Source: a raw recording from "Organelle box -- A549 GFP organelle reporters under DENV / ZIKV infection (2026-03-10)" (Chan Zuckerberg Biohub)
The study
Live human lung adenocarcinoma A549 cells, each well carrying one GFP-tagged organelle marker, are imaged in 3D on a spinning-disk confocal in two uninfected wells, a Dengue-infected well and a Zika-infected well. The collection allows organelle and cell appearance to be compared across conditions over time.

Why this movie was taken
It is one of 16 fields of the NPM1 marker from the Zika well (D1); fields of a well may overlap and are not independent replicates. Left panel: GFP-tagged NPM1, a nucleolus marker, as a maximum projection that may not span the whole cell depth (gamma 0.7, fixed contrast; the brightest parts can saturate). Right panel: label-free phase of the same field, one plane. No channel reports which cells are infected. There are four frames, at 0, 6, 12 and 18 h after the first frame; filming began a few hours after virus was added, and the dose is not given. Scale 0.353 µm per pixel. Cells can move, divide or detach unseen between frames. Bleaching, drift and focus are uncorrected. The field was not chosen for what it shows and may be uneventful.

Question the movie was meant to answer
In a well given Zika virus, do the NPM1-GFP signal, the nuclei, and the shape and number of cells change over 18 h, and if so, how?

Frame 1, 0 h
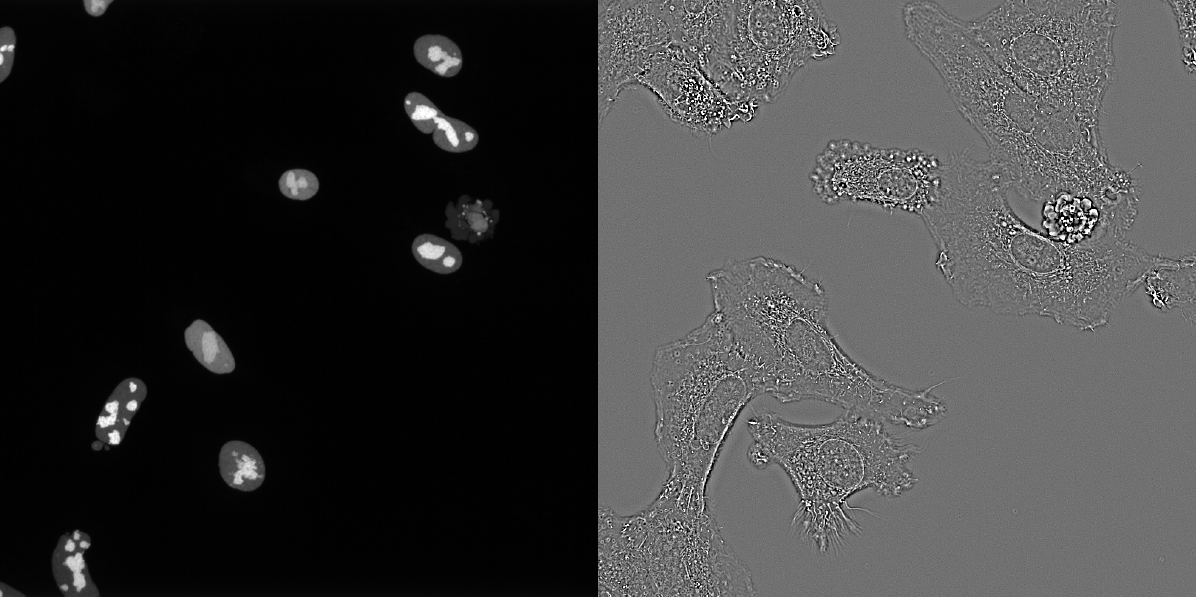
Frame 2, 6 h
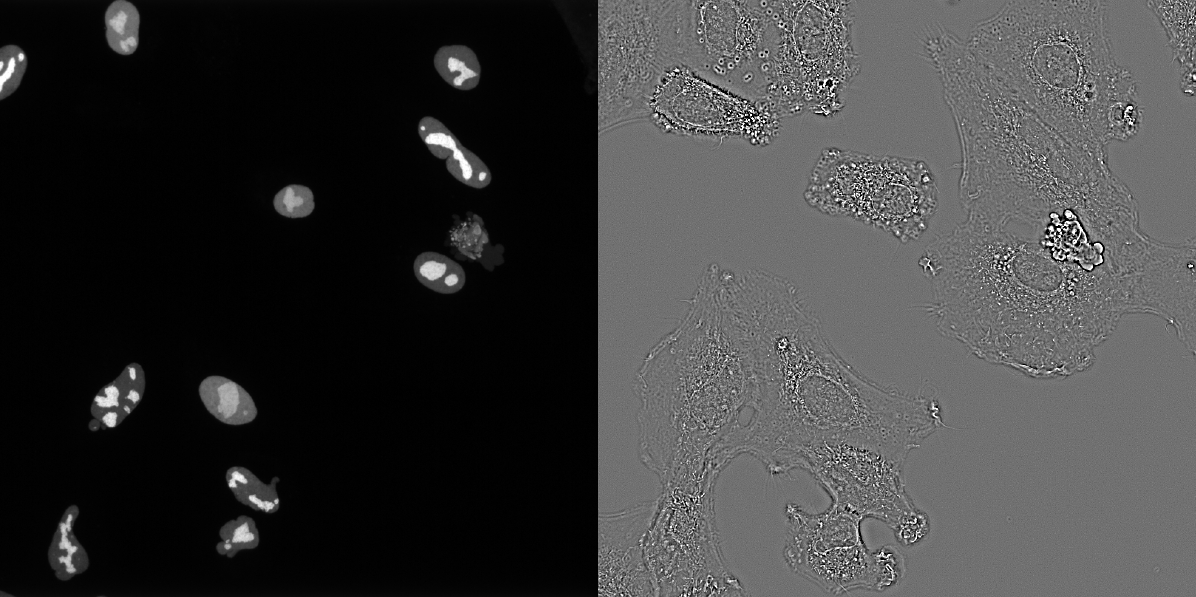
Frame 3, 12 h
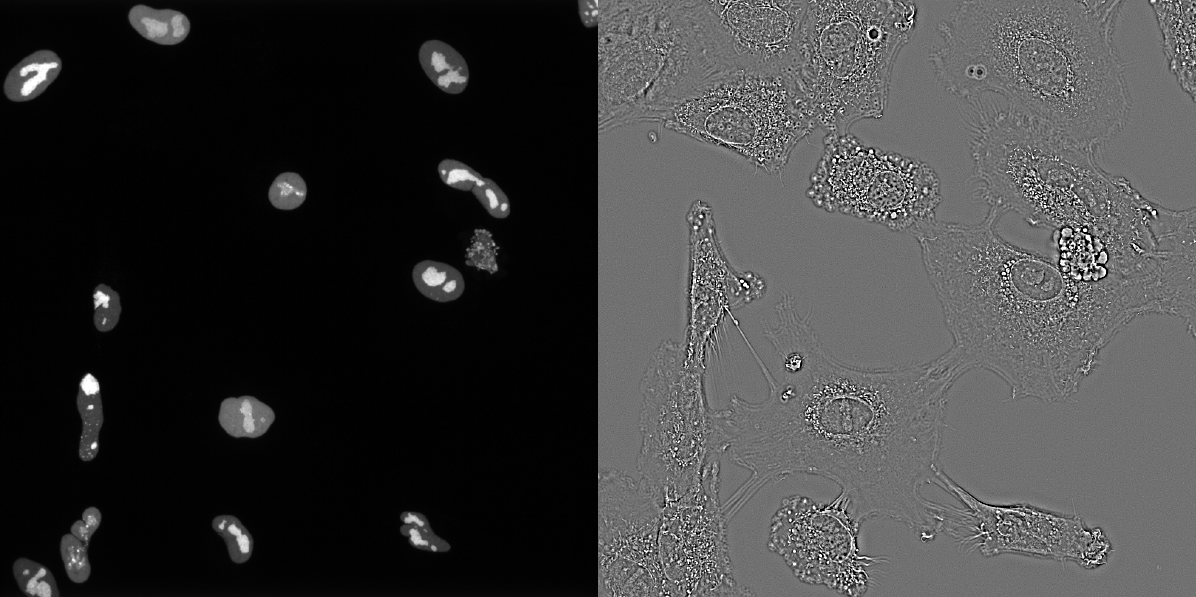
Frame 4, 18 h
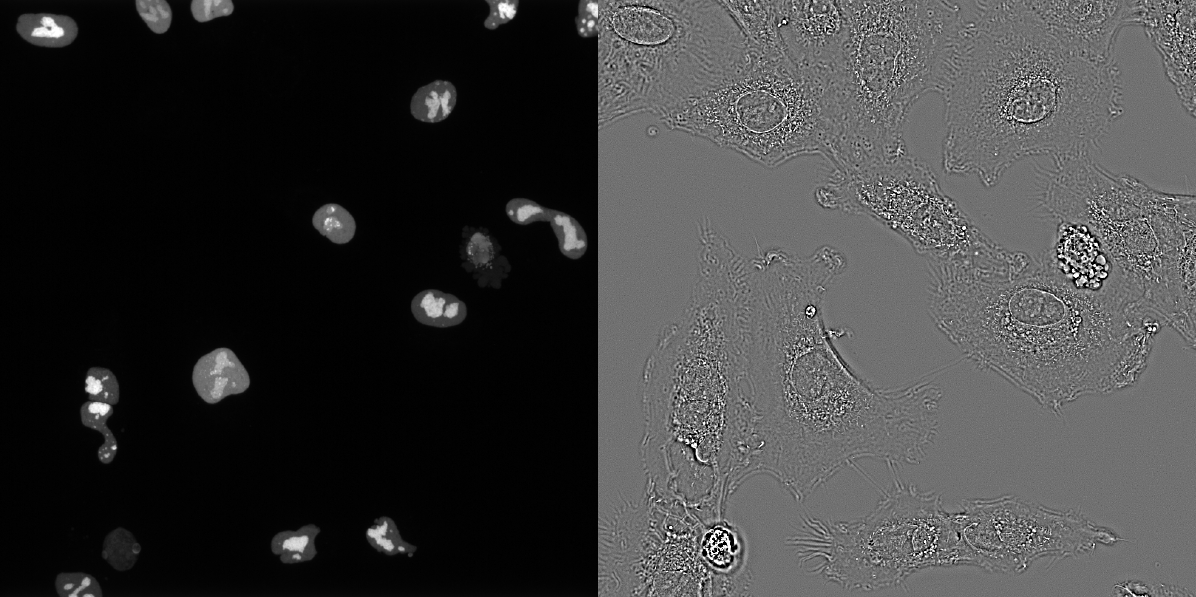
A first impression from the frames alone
A blebbing cell breaks its nucleolus into bright granules, then spreads again. The frames show this cell contracted, with a blebbed margin, at 0, 6 and 12 h. Its nucleus goes from one compact, low-contrast nucleolus at 0 and 6 h to small bright granules over less area at 12 h. The granules persist at 18 h, when the cell has elongated and lost most blebs. Granules brighter than the original nucleolus suggest that NPM1 condensed locally rather than simply leaking out. In other work, blocking Pol II or CDK activity unravels nucleoli into bead-like strings, whereas Pol I inhibition tends to round them up; the granules resemble the first, but that is inference. The order is notable: blebbing persisted before nucleolar disruption, and cell shape recovered without the nucleolus recovering. Cell shape and nucleolar order may therefore be uncoupled, or the cell may be surviving a transcription block.

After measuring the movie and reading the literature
Nucleoli turn grainy late in Zika-exposed cells
In one well given Zika virus, about 8 cells across three fields showed small bright NPM1 granules in their nucleoli (the ribosome factories) at 12 or 18 hours, not at 0 or 6 hours and not in the two uninfected fields or one Dengue field examined; whether the virus causes this is untested.

The first reader's cell is real. Its nucleolus is smooth at 0 and 6 h and carries sharp bright granules at 12 and 18 h. The brightest point rises from 1.15-1.18 to 1.70-1.91 times the nucleolar median while total nuclear GFP, nuclear edge sharpness and nuclear integrity hold. No pixel saturates. A maximum projection could merge depths but cannot add light to make such spots. NPM1 became locally concentrated; a dimmer nucleolar body persists, so the nucleolus did not simply break up.

The cell is not alone. I scored 314 shuffled nuclei from six movies. All 13 marked as granular came from the Zika well at 12 or 18 h: 13 of 82 nucleus-frames, about eight cells in three of three fields, against 0 of 74 earlier, 0 of 98 uninfected and 0 of 54 Dengue. At single times the counts are 7/40 against 0/40 and 6/42 against 0/46 (p about 0.01). Close views of fields 9 and 14 and a second main-movie cell show smooth nuclei becoming speckled.

Several measurements weaken this. Scoring was only partly blind. An automatic peak measure over all nuclei gave 8/82 against 2/86 late controls (p=0.053), with nothing at lower thresholds, because normal lobed nucleoli also score. Among nuclei with high diffuse NPM1 it gave 7/38 against 0/29 (p=0.016), but this depends on the cut-offs, and there are only 14 late uninfected nuclei in the class. I had read this class as a precondition. The lower-left nucleus argues otherwise: it seems to go from bright nucleoli to granules with raised nucleoplasm, then a dying nucleus lies nearby. Its tracking is uncertain.

Blebbing is incidental as far as tested, since several granulating cells are spread. The order blebbing, granules, recovery of shape rests on one cell. A Pol II or CDK block is possible but weak: flavopiridol raised nucleoplasmic NPM1-GFP and dissolved nucleolar boundaries (PMC10723795), whereas the target's nucleoplasm fell and its body persisted.

Zika is already known to disturb NPM1 in neural nucleoli (PMC5709411). What remains new is the granular form, with NPM1 retained, hours into filming in A549 cells; I found no report of it.

Seen: late granulation in about eight cells of one Zika well. Untested: infection of those cells, cause and mechanism. I put virus-associated nucleolar stress at about 55%; pre-death stress or a well effect could do it. Replicate wells with viral antigen, UBF, fibrillarin and nascent RNA would decide.

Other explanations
1) General stress or pre-death change, not specific to Zika: about 20%. For: the lower-left main nucleus is replaced near its place by a dim dying one at 18 h, and dying nuclei in field 9 hold dim puncta; links across 6 h are uncertain. Against: the target regained an elongated shape, and 0/152 control nucleus-frames were scored granular. 2) Well effect (medium, light, temperature, position): about 13%; one Zika well cannot exclude it. 3) Pol II/CDK-type transcription block: about 10%. For: globules with total GFP kept; the lower-left nucleus also shows raised nucleoplasm, as in PMC10723795 under flavopiridol. Against, in the target: nucleoplasm fell slightly and a nucleolar body remains. 4) Image artefact (focus, saturation, projection, folds): about 2%. A maximum projection does not add overlapping layers, so it cannot make spots brighter than their brightest voxel, but it can stack separate depths into one outline and may miss depth; size reduction would dim small spots. Edge sharpness of granular nuclei matches others of their class (median 0.277 against 0.279). 5) Mitosis or early G1 in the target: under 1%. 6) Normal lobed or reticulate nucleoli: they explain the 5 control nucleus-frames above 1.6 (uninfected 2 early, 1 late; Dengue 1 early, 1 late), and one late Zika frame, but not smooth-to-granular change in the target.

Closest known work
Nearest, opened in passages: PMC5709411. Zika disrupts nucleoli in neural progenitors and neurons: nucleoplasm-normalised nucleolar NPM1 about 40% lower and NPM1 territory reduced in antigen-positive cells; capsid alone lowers nucleolar NPM1. Same: Zika, NPM1, nucleolar change. Different: fixed neural cells at days, loss of signal, no bright granules in the passages read; here live A549, hours, total kept, local brightening. What is left as new is only the granular form and its timing. PMC10723795 (opened in passages): live NPM1-GFP; CDK inhibition gives many globules with raised nucleoplasm, Pol I inhibition concentrates NPM1 in remnants. Same: globules, total conserved. Different: drugs, RPE1, nucleolar boundary lost with CDK inhibition. PMC5165206 (opened in passages): Schmallenberg virus disperses B23/NPM1 to nucleoplasm; not granules. PMC7260208 (not opened, abstract opening): dengue capsid motion in live infected cells. PMC6497782 (not opened, abstract opening): nucleolar responses to proteotoxic stress.

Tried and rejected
Within-nucleolus high-pass deviation ranked bright compact nucleoli and missed the target; dropped. Small-disc top-hat found granular cells but also lobed nucleoli and dead fragments. Peak / nucleolar median: 7 of the top 8 were scored granular, but 6 of the 13 scored frames fall below 1.5 and are not separated from controls by it; over all nuclei the late difference is not significant at any threshold (best p=0.053). Scoring was only partly blind because Zika examples had been seen first, and all counts rest mainly on it. My earlier reading that only cells with prior diffuse NPM1 granulate is withdrawn: the class was defined at the time of scoring and the lower-left nucleus may contradict it. Granules in very bright nucleoli could be hidden by saturation, so Zika specificity among such cells is unknown.

